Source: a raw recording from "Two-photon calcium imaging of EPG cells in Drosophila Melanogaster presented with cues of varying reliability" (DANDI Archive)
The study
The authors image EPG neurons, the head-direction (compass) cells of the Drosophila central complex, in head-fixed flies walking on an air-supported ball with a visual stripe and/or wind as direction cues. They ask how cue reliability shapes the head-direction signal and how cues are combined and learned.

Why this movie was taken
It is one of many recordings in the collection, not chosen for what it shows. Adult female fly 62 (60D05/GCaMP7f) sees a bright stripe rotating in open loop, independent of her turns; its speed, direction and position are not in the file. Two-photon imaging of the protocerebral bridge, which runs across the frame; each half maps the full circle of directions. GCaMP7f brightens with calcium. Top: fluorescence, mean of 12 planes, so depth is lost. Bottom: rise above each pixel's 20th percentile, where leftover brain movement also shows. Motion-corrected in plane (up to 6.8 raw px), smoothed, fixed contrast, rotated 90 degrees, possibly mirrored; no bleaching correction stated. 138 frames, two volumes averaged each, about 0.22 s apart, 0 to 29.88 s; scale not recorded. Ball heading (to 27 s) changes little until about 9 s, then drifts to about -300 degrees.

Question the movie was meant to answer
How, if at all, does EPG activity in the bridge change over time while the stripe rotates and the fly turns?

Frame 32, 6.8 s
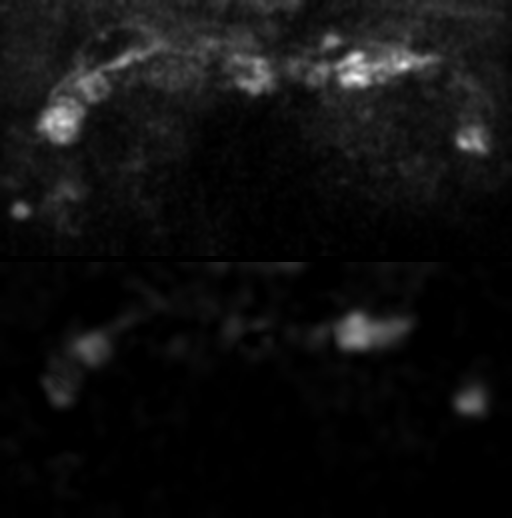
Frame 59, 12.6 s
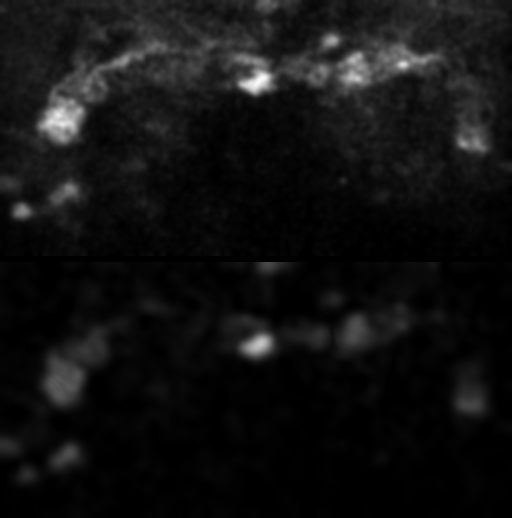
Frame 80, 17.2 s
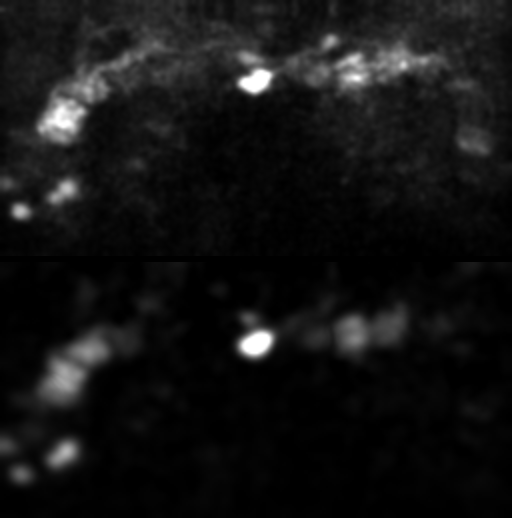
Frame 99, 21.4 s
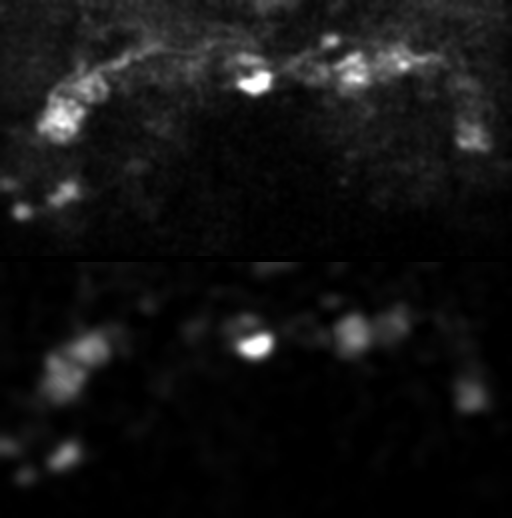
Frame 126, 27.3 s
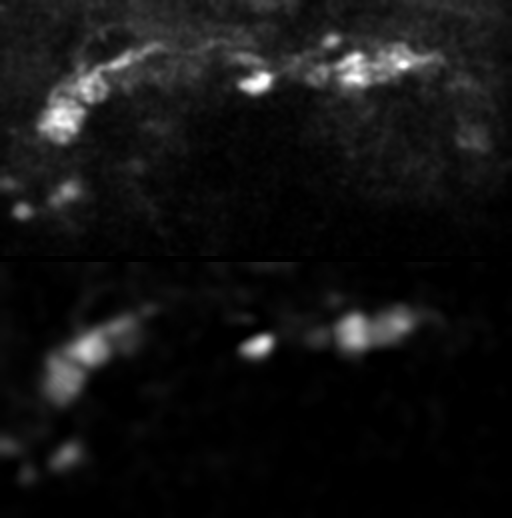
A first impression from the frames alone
The EPG bump rocks between neighbouring directions on a ~1.9 s beat instead of circling with the stripe or following ~300 degrees of turning. Seen: from about 6 s both copies move together by about one glomerulus and back (back at 17.0, 18.8, 22.9, 24.6 s; forward at 17.9, 19.6, 23.8, 25.5, 29.0 s), and strong activity stays on the same stretch while ball heading drifts to about -300 degrees. Known: an anchored bump should follow a cue, and a bump driven by self-motion should drift with turning; this one does neither. Inference: the stripe may be too fast or unreliable to capture the bump, so it only tugs a bump held by something else, such as learned ring-neuron weights, a fixed scene cue or wind. This would be a partial-capture regime between following and ignoring a cue.

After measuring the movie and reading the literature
Compass activity rocks at a fast stripe's pace
In this one recording the activity peak in a fly's compass cells rocked out and back in 12 of 12 beats of about 1.9 seconds, probably once per lap of a fast circling stripe, instead of going round with the stripe; stripe position was not recorded here, so that link is inferred.

The test that would settle this cannot be run: stripe position and full-rate yaw are not in the file. What follows about the stripe is inferred.

Seen: in this recording the activity bump rocks in both halves of the bridge with a 1.9 s period. In raw dF/F it returned in 12 of 12 beats; with each position scaled to its own range, in 9 of 12, with 2.27 net turns overall. The claim of rocking is therefore firm for raw brightness and weaker after scaling. The angle usually stays within about 35 degrees of its mean but reaches -89 degrees, wider than the one glomerulus first reported.

Could processing produce it? The 12-plane mean loses depth but cannot make separate glomeruli alternate. Averaging two volumes gives 0.22 s frames, ample for 1.9 s. The 20th-percentile baseline of the display was not used; profiles come from the upper panel. Residual horizontal shift at the beat exceeds other frequencies but is 0.07 pixel. The 30 s excerpt gives only 12 beats after 6 s. Clip timing may be off by several per cent.

Inferred: the stripe paces the beat. It is present in 4 of 5 open-loop movies, 3 of 4 flies, and absent from the one closed-loop movie, whose fly barely turned. Listed fastest laps are 2.0 and 1.8 s; the measured period is 5% from either. In fly 62's two movies 5 of 6 regions agree in phase, but that is about one independent comparison, with a 1-in-7 chance match, and the sixth disagrees by 97 degrees. The beat was already present, weakly, when the fly was nearly still, which speaks against turning as its source; three cycles only.

So the bump does follow a cue's timing, contrary to the first reader, but in this recording it does not go round with it. This does not generalise: fly 63 made 4-5 full turns in 12 beats, netting 6-7. Nor is indifference to turning secure. The averaged bump moved +105 degrees against -295 of heading here, and +286 against -319 in the same fly's other movie, with unknown sign.

Untested: why capture is incomplete. A speed limit, a blind sector behind the fly (PMC9729112 excluded such positions), learned weights, and circulation through a dim sector all remain. Wind has no support.

The nearest paper opened is the source, PMC12321575, which describes the stimulus and shows bumps following some cue shifts only. What might be new is the out-and-back movement per lap, unless Extended Data Fig. 7, which I could not see, plots it.

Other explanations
Full circulation with a dim sector, looking like rocking: about 25%. For: +f exceeds -f, far-end activity at its own phase until about 23 s, 2.27 net turns after rescaling. Against: 12 of 12 raw and 9 of 12 rescaled beats return, and about 12.6 turns would be needed.
Fly's own turning oscillates: about 6%. Heading at 1 s sampling shows R2 0.07-0.10 at 0.528 Hz, inside the range at other frequencies (0.01-0.27). The 0.528 Hz rate is above the 0.5 Hz sampling limit, so the test is weak. Fly 66 gave R2 0.21, without a comparison at other frequencies.
Intrinsic rhythm: about 4%; common period and closed-loop absence speak against it, but that control fly was mostly still.
Stripe itself oscillates or jumps: about 3%; Methods say it rotates.
Brain motion, averaging or display: about 1%.
Wind or a fixed scene cue holding the bump (first reader): no evidence for wind, the Methods name only the stripe; one missing top arena panel is a fixed feature and was not tested.

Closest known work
Nearest, opened in part: PMC12321575, the source paper. Same: same dataset and stimulus, and bumps that follow some cue shifts and ignore others. Differs, so left as possibly new: beat-by-beat out-and-back movement under a fast circling stripe, unless Extended Data Fig. 7 plots it.
PMC9729112, opened at selected passages: open-loop bar at about 18 deg/s; excluded bar positions 150-210 degrees behind the fly as unseen. Ten-fold slower; it supports the blind-sector rival.
PMC5440168, opened at selected passages: angular-velocity input to the compass; no fast open-loop stripe result in what I read.
PMC9770022, abstract only: rat head-direction cells lose directionality as rotation speed rises; different animal, real rotation.
PMC4704792 and PMC7753972, ids tried from memory, are not in the open collection, so their content was not tested.

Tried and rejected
Heading test at 0.528 Hz: no excess in the main movie, but too coarsely sampled to count for much. First ring-vector run failed on missing values; redone. Net winding over the clip depends on brightness scaling, so beats were counted under both scalings. Threshold-crossing step times missed beats (main mean 2.05 s, SD 0.58; 11 intervals, one of 3.82 s), so they neither confirm nor refute strict regularity; spectra were used. Cross-movie phase match was first read as strong evidence and is now counted as one comparison. Closed-loop spectrum added: no beat. Resampling the main movie to the closed-loop frame spacing keeps the beat (0.79), so the slower frame rate does not explain its absence there. Literature searches found no matching report.

